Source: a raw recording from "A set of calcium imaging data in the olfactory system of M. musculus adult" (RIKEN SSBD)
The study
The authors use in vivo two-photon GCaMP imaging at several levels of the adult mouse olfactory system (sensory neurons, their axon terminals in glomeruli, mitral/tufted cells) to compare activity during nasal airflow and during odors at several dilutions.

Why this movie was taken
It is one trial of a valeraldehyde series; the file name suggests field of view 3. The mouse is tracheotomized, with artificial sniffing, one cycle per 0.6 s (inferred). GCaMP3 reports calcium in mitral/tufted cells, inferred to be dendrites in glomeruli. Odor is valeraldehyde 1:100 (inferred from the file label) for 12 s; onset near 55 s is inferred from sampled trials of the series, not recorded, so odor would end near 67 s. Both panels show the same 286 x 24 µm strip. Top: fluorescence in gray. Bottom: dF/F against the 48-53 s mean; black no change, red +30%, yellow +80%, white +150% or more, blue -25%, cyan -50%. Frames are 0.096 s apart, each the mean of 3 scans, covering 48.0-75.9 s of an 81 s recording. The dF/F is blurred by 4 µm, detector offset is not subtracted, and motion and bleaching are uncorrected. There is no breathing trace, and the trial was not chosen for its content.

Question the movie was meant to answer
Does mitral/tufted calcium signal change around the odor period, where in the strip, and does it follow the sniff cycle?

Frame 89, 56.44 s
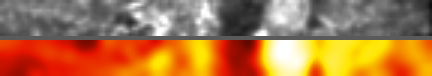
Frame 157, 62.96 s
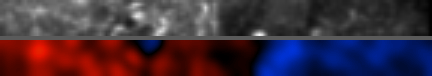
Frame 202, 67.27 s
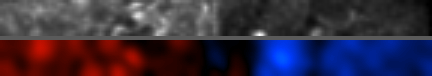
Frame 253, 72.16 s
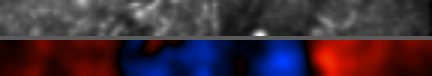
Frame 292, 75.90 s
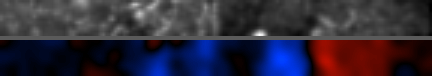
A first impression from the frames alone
A once-per-sniff rhythm appears after the inferred odor end, grows over about seven sniffs to about +50%, then slowly wanes. Seen: the territory is flat and about 13% low at 67 s. From about 68.3 s it peaks at -3, +18, +31, +37, +41, +44, +48 and about +50% on successive cycles, then eases to +36% by 75.5 s. The swing is about five times the pre-odor ripple. A return of clean-air drive would not predict this size, nor the rise followed by decline. Inference: as residual odor clears, the glomerulus may pass back through its best concentration range, so sensory neurons silenced by too much odor become rhythmic again. Post-inhibitory rebound or increased airflow sensitivity are alternatives. Such an after-response could extend or confuse the odor code after the stimulus is gone.

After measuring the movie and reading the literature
Glomerulus quieted by strong odor pulses again afterwards
In 4 of 4 trials from one field of a mouse olfactory bulb, a patch that was first excited by a strong odor and then fell below its starting calcium level began to pulse once per sniff about when the odor should have ended, growing over about six to eight sniffs and then easing; the cause was not tested.

First, what could not be tested: odor concentration at the nose, valve timing, sensory-neuron signal, lower dilutions and blanks. The cause is therefore open, and the count is four trials from one field.

What is seen is solid. At the right end of the strip a territory of mitral/tufted dendrites responds strongly when valeraldehyde arrives, collapses within about five seconds to 14% below baseline, and stays nearly flat while the left end keeps following the sniffs. Soon after the left rhythm stops, the territory pulses once per sniff. Peaks climb from -2% to +49% over eight sniffs, then ease to +32%, within about four points of the first reader's values. The same happens in 4 of 4 trials, with a swing 5.1-6.3 times the clean-air ripple. The first small peak falls 12.75 s after response onset each time, even in trial 17, whose onset is late. A slow lift accompanies the rhythm, and the excerpt ends before the fade is complete.

Artefact is unlikely. The gray panel agrees with the decoded dF/F, and a stationary bright spot and the left field lack the rhythm. Frame shifts share 11-43% of its variance, but were measured on the pulsing tissue itself. Averaging and blur cannot make a territory-specific 0.6 s rhythm.

Why it happens is inferred. The territory leads the mid field by more after odor than in clean air in 4 of 4 trials, arguing against an unchanged airflow response. But the lead clearly equals the early-odor lead in only two trials, trial 18 lies nearer clean air, and the reference rhythm is weak. Absolute phase depends on the period assumed. The map resembles the odor map, which shows the same tissue and not the same cause.

My leading reading, at about one in two, is that overdriven sensory neurons recover as the odor tail thins. Growth followed by easing fits, and a review expects sensitive neurons to fall silent at saturating concentration. Against it, the neighbouring low compartment, equally or more strongly driven at onset, stays depressed in 4 of 4 trials, and the mid field dips after odor. Places that dipped most also pulse most in trials 16-18, as release from inhibition would predict. Slow rebound, raised airflow gain and simple recovery from adaptation all remain possible, so the interpretation is only partly supported.

The nearest paper that I opened reports glomerular OFF responses and rebound after suppression in mouse mitral/tufted dendrites. What is left as new is the sniff-by-sniff structure and its growth and easing after strong initial excitation. The likely source paper was not available, nor were three close papers. This is a repeatable new case of a known kind. A photoionization trace with terminal imaging at several dilutions would decide the cause.

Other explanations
1. Release or rebound after inhibition in the bulb, on a continuing airflow input (about 0.25). For: below baseline in late odor in 4 of 4; places that dip most pulse most (r = -0.58 to -0.83 in trials 16-18); glomerular OFF responses and rebound are published (PMC13066794); mid field depressed after odor. Against: the simplest rebound would be largest at first, but a slow one is possible; the low compartment is below baseline and does not rebound, 4 of 4.
2. Clean-air mechanosensory drive with raised gain (about 0.14). For: sniff-locked ripple exists before odor; phase in trial 18 is near clean air. Against: 5-6 times larger, and phase lead increased in 4 of 4 (though stronger drive can advance a calcium peak).
3. Recovery from adaptation with near-constant residual odor on nose or tubing (about 0.10). Differs from the lead only in what sets the growth; not separable here.
4. Motion, focus, decoder or splice (about 0.03). Against: gray panel agrees; spot and left field lack it; 4 of 4. For: 11-43% of rhythm variance is shared with measured shift.

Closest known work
Nearest that I opened: PMC13066794 (passages), mouse mitral/tufted glomerular dendrites with inverted OFF responses and rebound after suppression, odor timing checked by PID. Same: activity after odor where signal was low during odor. Left as new: once-per-sniff structure, its growth and easing over sniffs, and a territory that was first strongly excited.
PMC8369031 (opened): review; sensitive receptor neurons silent at saturating concentration, in vivo imaging mostly tonic except Lecoq 2009. No post-odor rhythm in passages read.
PMC3578271 (passages): OFF responses and rebound in juxtaglomerular neurons; different cells.
PMC6397952 (passages): mitral/tufted responses to two-fold concentration decrements; not odor removal after silencing.
PMC4585128 (passages): peripheral habituation lasting minutes after 30 s odor.
PMC4672005 (passages): cites Lecoq 2009 for strong peripheral adaptation at high concentration.
PMC7378796 (passages): sniff-locking of sensory and mitral/tufted calcium; no after-rhythm in passages read.
PMC11908152 (opened, search words did not match): abstract reports non-monotonic concentration responses.
Not open: Lecoq 2009 PMC6666444, Patterson 2013 odor afterimage PMC3761593, Ghatpande and Reisert 2011 PMC3098702.

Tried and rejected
Motion or splice: unlikely, not fully separable because shift was measured on the pulsing tissue; the first attempt failed on a function argument. Optical spill: rejected for the territory, which has the largest rhythm in the strip then; not rejected for the 0.03-0.04 ripple in the low compartment. Absolute phase over 20 s: abandoned as a precise measure, two- to three-fold change between periods 0.600 and 0.604 s. Fixed-clock noise: rejected, trial 17's restart is late with its onset.
Excerpting and processing: 3-scan averaging gives 0.096 s samples, about six per cycle, so peaks are slightly blunted and timed to about one frame. A faster rhythm aliasing to 0.6 s in only this territory is implausible, and the same period is seen elsewhere during odor (inference). The 4 um blur can spread signal to neighbours but not make a rhythm. Unsubtracted offset changes percentages, not timing. Baseline is 48-53 s only. Large onset values may be clipped by the colour scale; after-response values are not. The excerpt stops at 75.9 s of 81 s, so the full fade is not seen.

